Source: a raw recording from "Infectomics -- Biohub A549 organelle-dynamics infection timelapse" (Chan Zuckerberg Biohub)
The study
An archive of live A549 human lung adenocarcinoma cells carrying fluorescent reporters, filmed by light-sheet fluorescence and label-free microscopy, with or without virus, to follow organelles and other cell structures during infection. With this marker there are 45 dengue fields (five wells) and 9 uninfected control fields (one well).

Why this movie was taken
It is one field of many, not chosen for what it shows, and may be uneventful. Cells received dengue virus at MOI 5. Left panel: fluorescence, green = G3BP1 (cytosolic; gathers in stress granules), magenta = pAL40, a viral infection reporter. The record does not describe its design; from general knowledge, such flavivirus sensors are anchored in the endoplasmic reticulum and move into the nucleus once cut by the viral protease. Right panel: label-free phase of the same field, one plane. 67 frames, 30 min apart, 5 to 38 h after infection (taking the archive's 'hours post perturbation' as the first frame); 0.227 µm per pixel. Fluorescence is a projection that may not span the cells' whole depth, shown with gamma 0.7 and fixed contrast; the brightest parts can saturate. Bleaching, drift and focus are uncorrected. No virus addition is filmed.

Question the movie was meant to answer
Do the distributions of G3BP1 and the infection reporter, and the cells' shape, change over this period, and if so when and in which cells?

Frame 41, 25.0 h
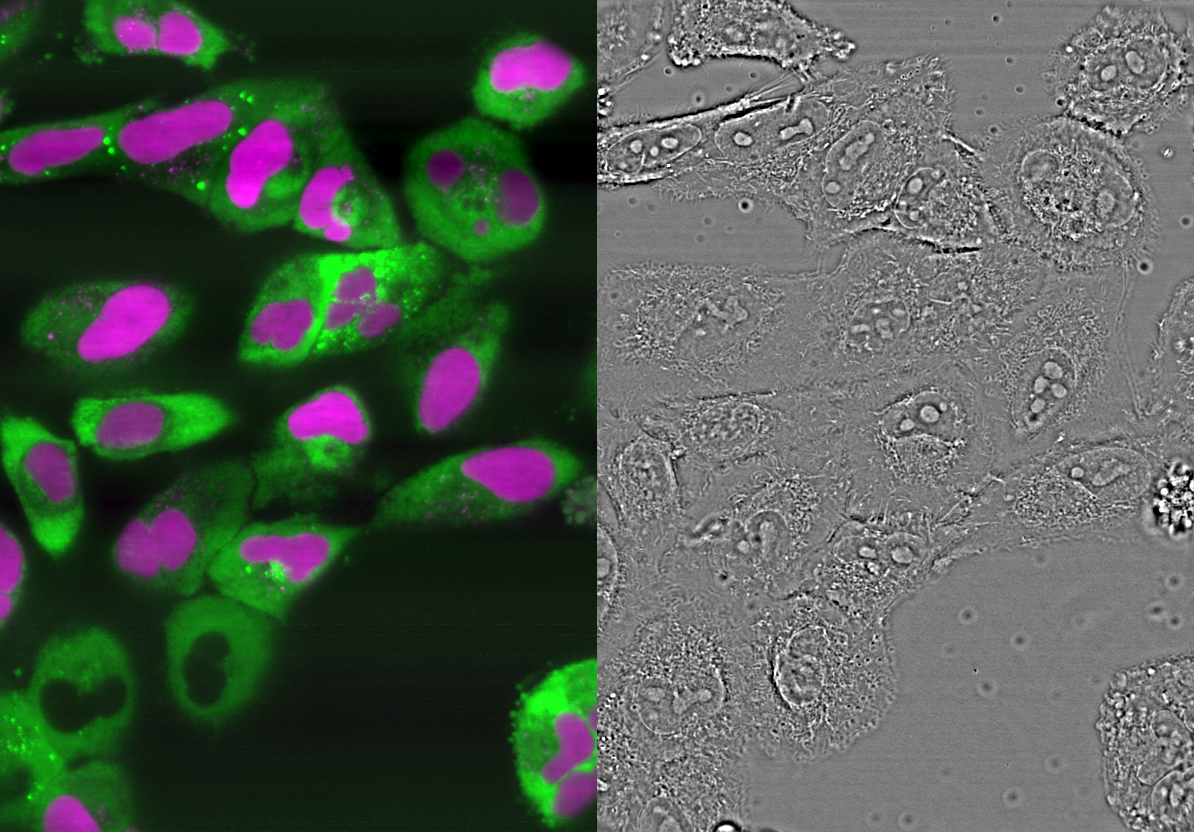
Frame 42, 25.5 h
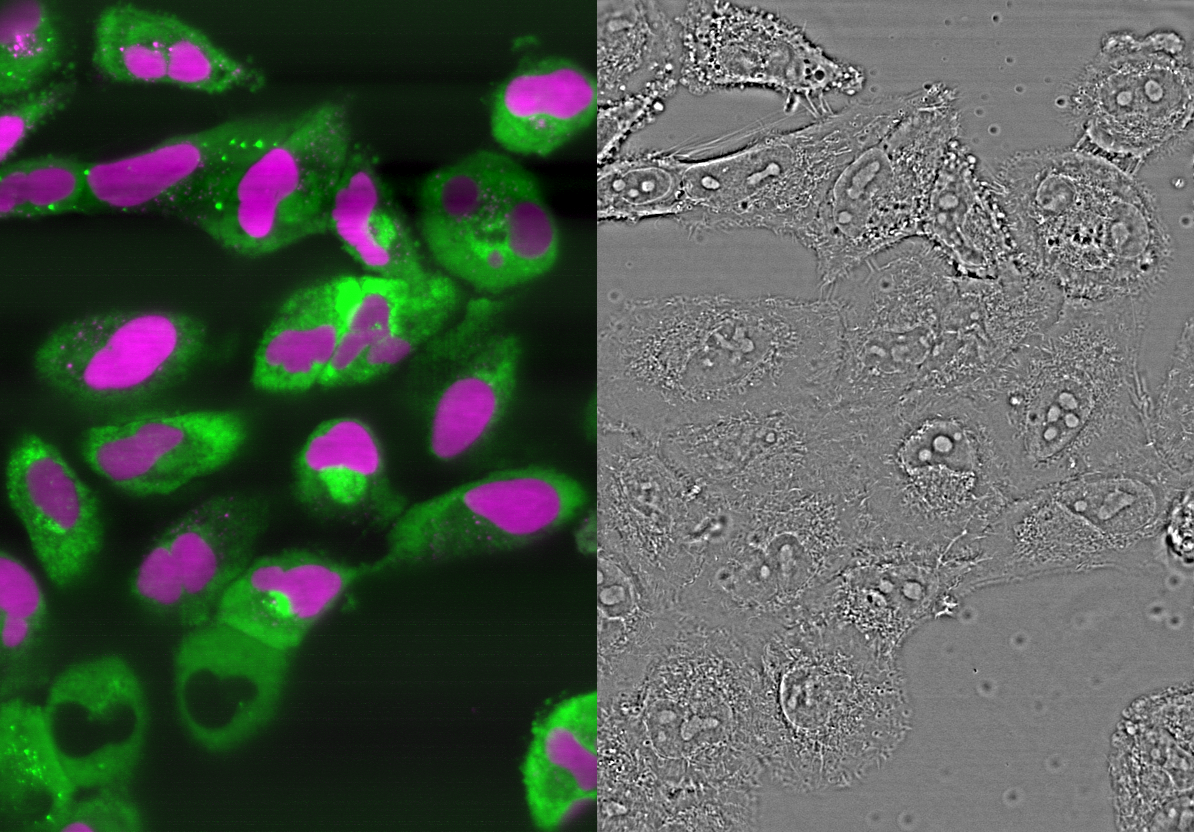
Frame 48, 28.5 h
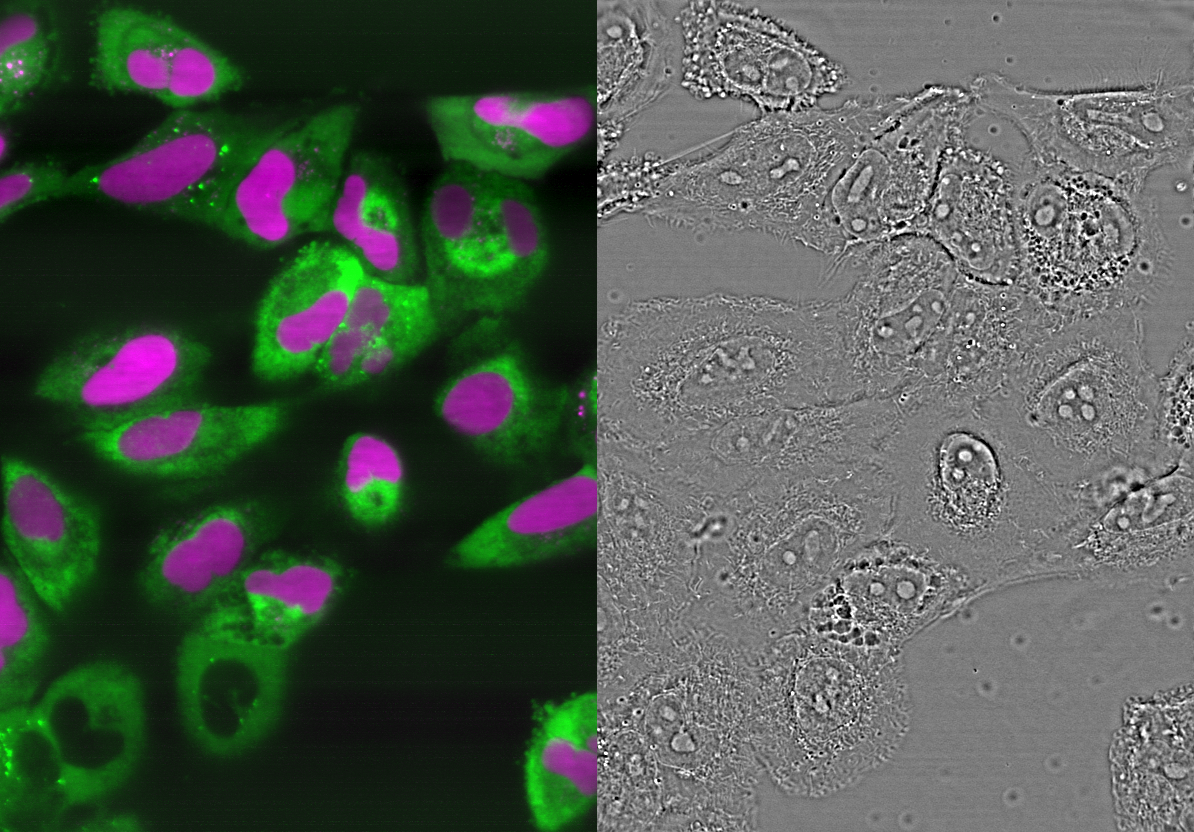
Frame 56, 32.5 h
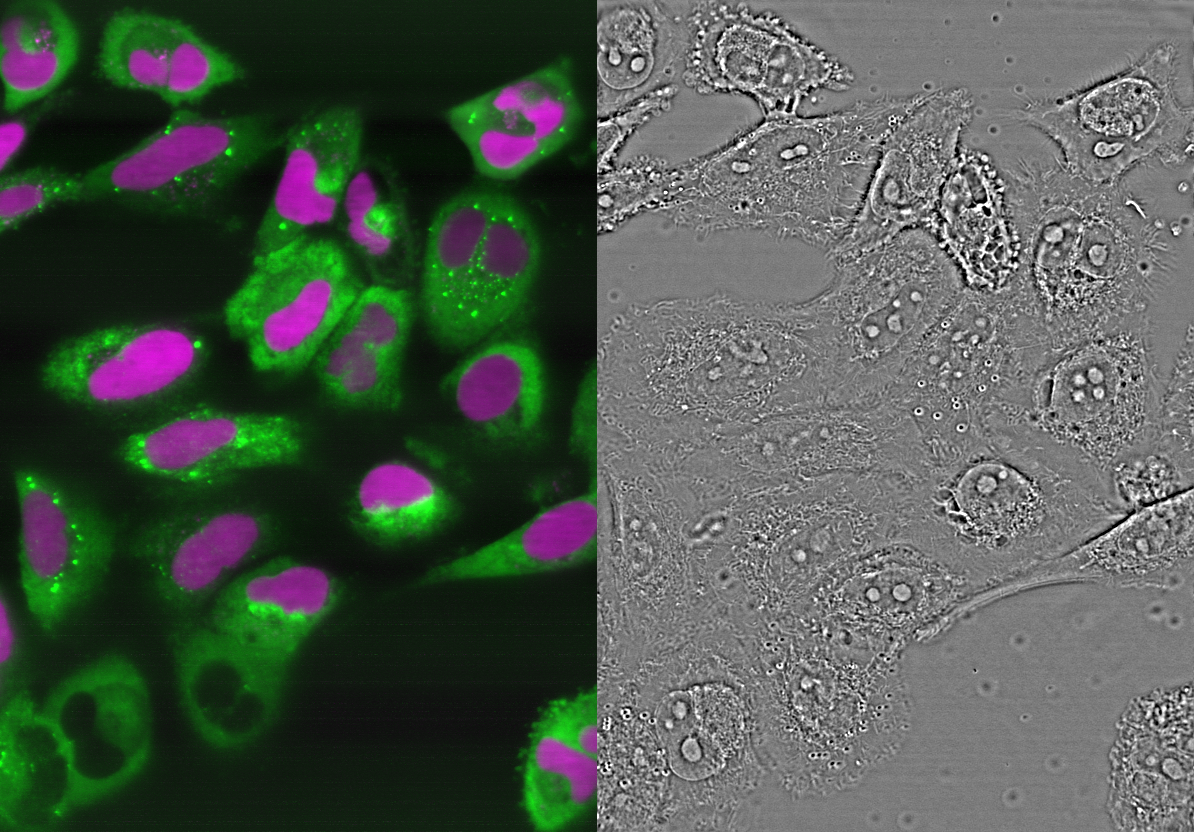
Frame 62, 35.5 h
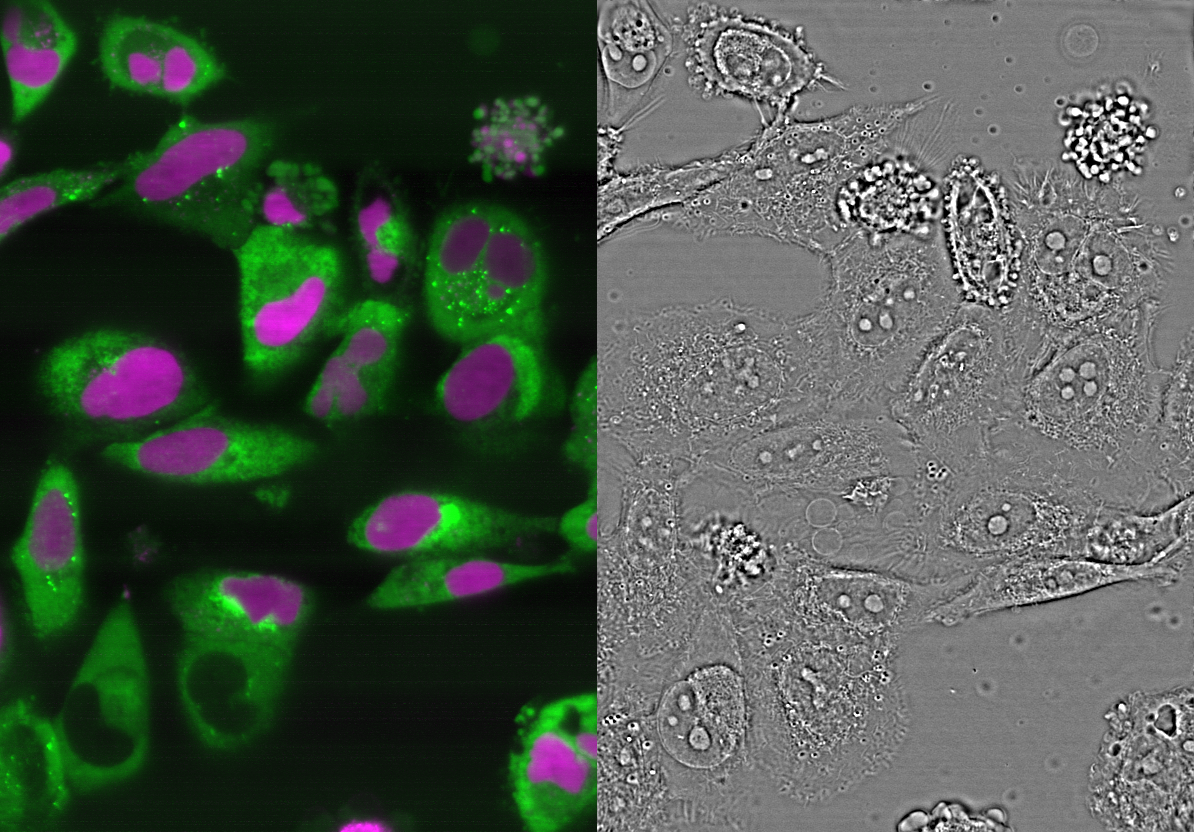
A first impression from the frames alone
Sister cells diverge: the daughter with early, recurring G3BP1 foci stays reporter-low, while the focus-free sister becomes reporter-bright and forms foci only about 13 h later. Seen: at 20.5-25.5 h both sisters have similarly weak nuclear pAL40. The right, lobed-nucleus daughter has many foci at 24.5-25 h, loses most at 25.5 h, has many again at 28.5-30 h and then smooths; its nuclear pAL40 stays weak. The left sister has no clear foci over this period, its nuclear pAL40 climbs from about 27.5 h to one of the brightest in the area, and it fills with foci between 37.0 and 37.5 h. Following the pair frame by frame, the late 'reporter-bright cell beside the inner gap' appears to be this left sister, which the notes did not state. Established: foci usually mark stalled translation, which would limit making both sensor and viral protease. Inference: early stress may restrain reporter or viral output in one sister, or a lower viral or sensor inheritance may do so independently. It is one pair, without viral staining, and differing nuclear shape and thickness affect intensity.

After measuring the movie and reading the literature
Sister cells part ways after dengue infection
In one pair of sister cells in a dengue-infected culture, the daughter with repeated small G3BP1 clumps gained and then lost an infection-sensor signal while its sister kept brightening; the clump-richer sister also ended dimmer in two of three other pairs, but clumps came clearly first in none of those three.

The cause is untested. No eIF2-alpha, RNase L or viral stain exists, and foci were not counted in the control.

What is seen concerns one pair. A cell in the island divides at 19-19.5 h into daughters with equal nuclear reporter (0.263 each at 20.5 h). The right daughter, with a trilobed nucleus, shows many small G3BP1 foci at 24-25 h and, after a gap, at 28.5-31 h. The left shows no clear foci until 37.5 h, when its spot count jumps from 6 to 48. By then its integrated nuclear reporter is over three times its sister's.

The first reader's account needs correcting. The left mean is already ahead before any foci, though integrated signal is equal until 25.5 h. The right daughter is not held low: it rises to 26.5 h, then loses over 40%, and its foci return at 35.5-38 h. A field jump at frames 41-42 coincides with the apparent loss of foci.

The declining cell looks ordinary. Of 35 long automated tracks reaching the end, 34 end at 0.31-0.85 of their peak and only the left daughter ends at it, though many tracks begin late.

Does the link repeat? Counting the index pair, the foci-richer sister ends dimmer in 3 of 4 pairs (index, B1, B2). But foci precede the reporter split in at most 1 of 4, the index pair, and there only by integrated signal. In B1 the split begins before clear foci; in B2 the foci-rich sister is first the brighter; in this movie's second pair a sister gains reporter while full of foci. Across 120 tracks in four dengue movies foci weakly precede a larger fall (rho -0.31, same sign in 4 of 4), but integrated signal gives -0.15 and 63 survivors give -0.14 (p 0.26), +0.16 in this movie. Population G3BP1 does not fall after foci.

Image formation could contribute. The projection may not span the cell, so 'focus-free' means none in the projected depth; nuclear thickness, overlap, shading and focus alter intensity. They do not easily explain an opposite course in neighbours at similar height in the field with agreeing whole-cell values.

Host shutoff is plausible but not shown. The nearest paper, PMC8177694, finds patchy RNase L activation in dengue-infected A549 cells that removes host but largely spares dengue mRNA; PKR acts at similar times. Either could make a host-made sensor decay without restraining virus. Unequal inheritance and general decline remain. What is new is a live sister pair, clear once, and a weak association to test.

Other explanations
1. R follows the ordinary rise and decline and L is the exception (about 25%; compatible with shutoff). Of 35 automated tracks of 25 frames or more reaching frame 66-67, 34 end at 0.31-0.85 of peak; 1 of 35, L, ends at its peak. R falls to about 0.58 of peak. Against: many tracks start at frame 41, so peaks are truncated; after relinking, one nucleus in A3 (of a binucleate cell) also ends near its highest value (0.33). It does not explain why the sisters differ.

2. Pre-existing difference between sisters (virus, sensor copies or chromosomes) causing both (about 20%). For: L's mean leads before foci; R has a trilobed nucleus, possibly from faulty mitosis. Against: integrated reporter equal to 25.5 h.

3. Decline or approaching death gives spots and lost signal (about 12%). For: the population effect is not significant among 63 survivors. Against: R survives to 38 h at steady area.

4. Projection, focus, shading, nuclear thickness and overlap as the whole cause (about 8%). For: both channels fall in R; jump at frames 41-42; partial-depth projection. Against: adjacent L rises at nearly the same rows; area-integrated and whole-cell values agree.

5. Foci restrain virus (first reader): not testable with a host-made sensor. Against it as a rule: track 161 in this movie rises 0.31 to 0.39 while full of foci, and the B2 foci-rich sister stays brighter for hours (0.65 v 0.43 at 28.5 h).

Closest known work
NEAREST: PMC8177694 (opened, passages): in dengue-infected A549 cells RNase L activation varies from cell to cell; host mRNA is lost while dengue mRNA largely escapes. Same: cell line, virus, patchy shutoff. Left as new: live tracking of sisters with a protease sensor, in one clear pair.

PMC7008361 (opened, passages): RNase L makes small punctate G3BP1-positive bodies distinct from stress granules in A549. The small foci here could be these. Differs: poly(I:C), not dengue.

PMC10653888 (opened, passages): in A549, DENV4 raises eIF2-alpha phosphorylation after 12 h, peaking at 24 h, with PKR-dependent translation arrest; loss of PKR impairs replication. Similar timing. Differs: no sister tracking in the passages; argues that the stress response helps the virus.

PMC5225315 (opened, passages): in Huh7, dengue represses host translation with no stress granules detected; arsenite granules correlate negatively with NS5; cites its group's earlier few sporadically oscillating granules. Differs: imposed stress, direction from virus to granules.

PMC9640912 (opened, passages): live dengue reporter, ER-anchored and freed to the nucleus by the viral protease. Same sensor principle; no sisters or G3BP1 in the passages seen.

PMC6613768 (search abstract only): Zika disrupts arsenite-induced stress granules.

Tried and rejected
A loose spot count scored nearly every cell positive; replaced by a stricter one excluding edges, nuclei and magenta puncta. A first cell-mask script failed; a check replaced it. Its G3BP1 totals were not used because the bright seam belonging to L went to R for several frames. Automatic mitosis detection was too noisy. First linking broke at the frame 41-42 jump and gave similar late correlations (-0.28, -0.21, -0.25; earlier +0.12, +0.14); redone after drift correction. Candidate pairs that were two nuclei of one cell were dropped (other2 213/214; main 78/79). Nuclear leakage in R rejected: whole-cell magenta fell too. Foci as a consequence of an earlier reporter fall is not excluded: past change correlates at -0.19 (p 0.037) overall, -0.02 to -0.09 within the late bins. Not run: foci count in the control, other lead times, other dengue fields.

